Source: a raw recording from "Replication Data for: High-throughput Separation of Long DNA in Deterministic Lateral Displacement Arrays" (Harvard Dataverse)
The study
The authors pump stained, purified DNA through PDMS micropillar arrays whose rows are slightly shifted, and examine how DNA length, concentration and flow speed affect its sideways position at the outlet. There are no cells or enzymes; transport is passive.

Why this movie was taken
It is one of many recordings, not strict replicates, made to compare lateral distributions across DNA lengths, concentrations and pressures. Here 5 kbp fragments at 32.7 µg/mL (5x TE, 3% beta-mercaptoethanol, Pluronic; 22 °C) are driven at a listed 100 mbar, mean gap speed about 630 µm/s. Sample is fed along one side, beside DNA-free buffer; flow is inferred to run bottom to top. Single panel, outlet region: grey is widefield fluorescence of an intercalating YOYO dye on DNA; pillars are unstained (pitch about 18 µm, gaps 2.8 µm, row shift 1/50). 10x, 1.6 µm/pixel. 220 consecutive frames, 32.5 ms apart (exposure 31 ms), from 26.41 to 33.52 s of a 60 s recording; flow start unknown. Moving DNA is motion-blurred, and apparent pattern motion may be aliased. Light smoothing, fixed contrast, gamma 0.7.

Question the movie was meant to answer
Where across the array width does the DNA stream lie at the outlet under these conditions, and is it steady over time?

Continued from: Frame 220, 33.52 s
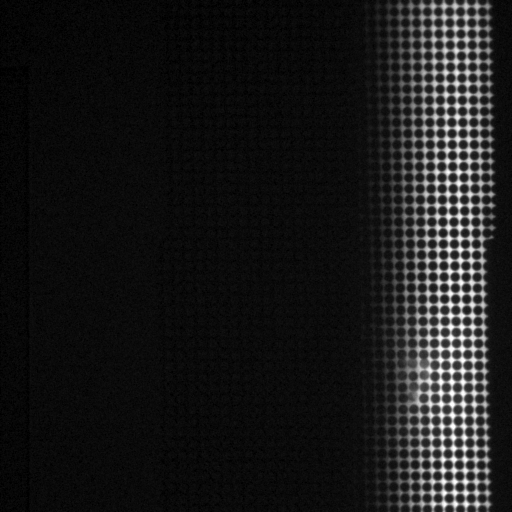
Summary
Purified 5 kbp DNA coils are carried passively by pressure-driven flow through a pillar array. Each row's slight shift divides the flow into lanes. In DLD arrays generally, objects below a critical size zigzag and keep their average lateral position, while larger ones are bumped along the tilted columns. From measured coils of similar length (PMC6432451) I estimate resting coils of 0.4 to 0.5 µm against a threshold near 0.6 µm, so zigzag is expected.

At 26.41 s the stream was already established: YOYO signal filled about ten columns beside one side wall, peaked a few columns in and faded over roughly five. It kept that profile through 28.16, 29.92, 31.77 and 33.52 s, with no visible concentration waves. Fluctuations of one to two percent travelled downstream along the lanes throughout, the fastest at a constant 480 µm/s or so, which shows directly that the DNA was flowing. The mid-lane DNA in view was therefore replaced about four times, and average fluid, by my estimate, nearly twice. The soft edge runs parallel to the wall to within about 3 µm, where full bumping would have carried it about 16 µm away, so the coils mostly zigzag. A hazy patch stayed fixed throughout.

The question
The DNA lies in a band about ten columns (roughly 180 µm) wide against one side wall, about a third of the array's 525 µm width, with no second band farther in. The movie answers the position clearly for this recording; frames at 26.41, 29.92 and 33.52 s show the same profile. The band and its flow speed were also steady over 7.1 s; slower drift lies outside this window. Calling the position "undisplaced" assumes the sample entered along this wall, and a weak net drift built up upstream is not excluded. Companion recordings of the same array at this concentration show that pressure matters: the band is broader and peaks farther from the wall at 20 mbar, and is narrower and closer to it at 500 mbar. Whether diffusion, drift or inlet sharing causes this is not settled here.

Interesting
1. A hazy patch over several pillars never moved, grew or dimmed. Its grey pillars suggest stained material above or below them, perhaps at an imperfect seal. In companion recordings the same pillars brighten when the stream covers them and go largely dark when it does not, so the patch is probably exchanging DNA and not a permanent deposit (moderate confidence). Focusing through it and flushing with buffer would test this.

2. The inner edge is soft over about five columns. Between 20, 100 and 500 mbar it narrows with speed, but much less than simple diffusion from a sharp boundary predicts, so an already broad inlet boundary or another source probably adds to diffusion (low to moderate confidence). Other work also finds that diffusion in DLD arrays does not simply add to the flow (PMC7559514). Comparing profiles at inlet, mid-array and outlet, and with small dye, would separate these.

3. DNA fills the gap added where the wall steps outward within about four rows, yet the outermost gaps reach only 50 to 60 percent of the peak and their DNA moves more slowly. The filling fits zigzag transport (moderate confidence). The dip is not mainly optical, since it almost vanishes in the recordings at 500 and 1000 mbar; weak drift away from the wall or DNA-poor wall flow could cause it (low confidence). Tracer beads below and above the critical size would distinguish these.

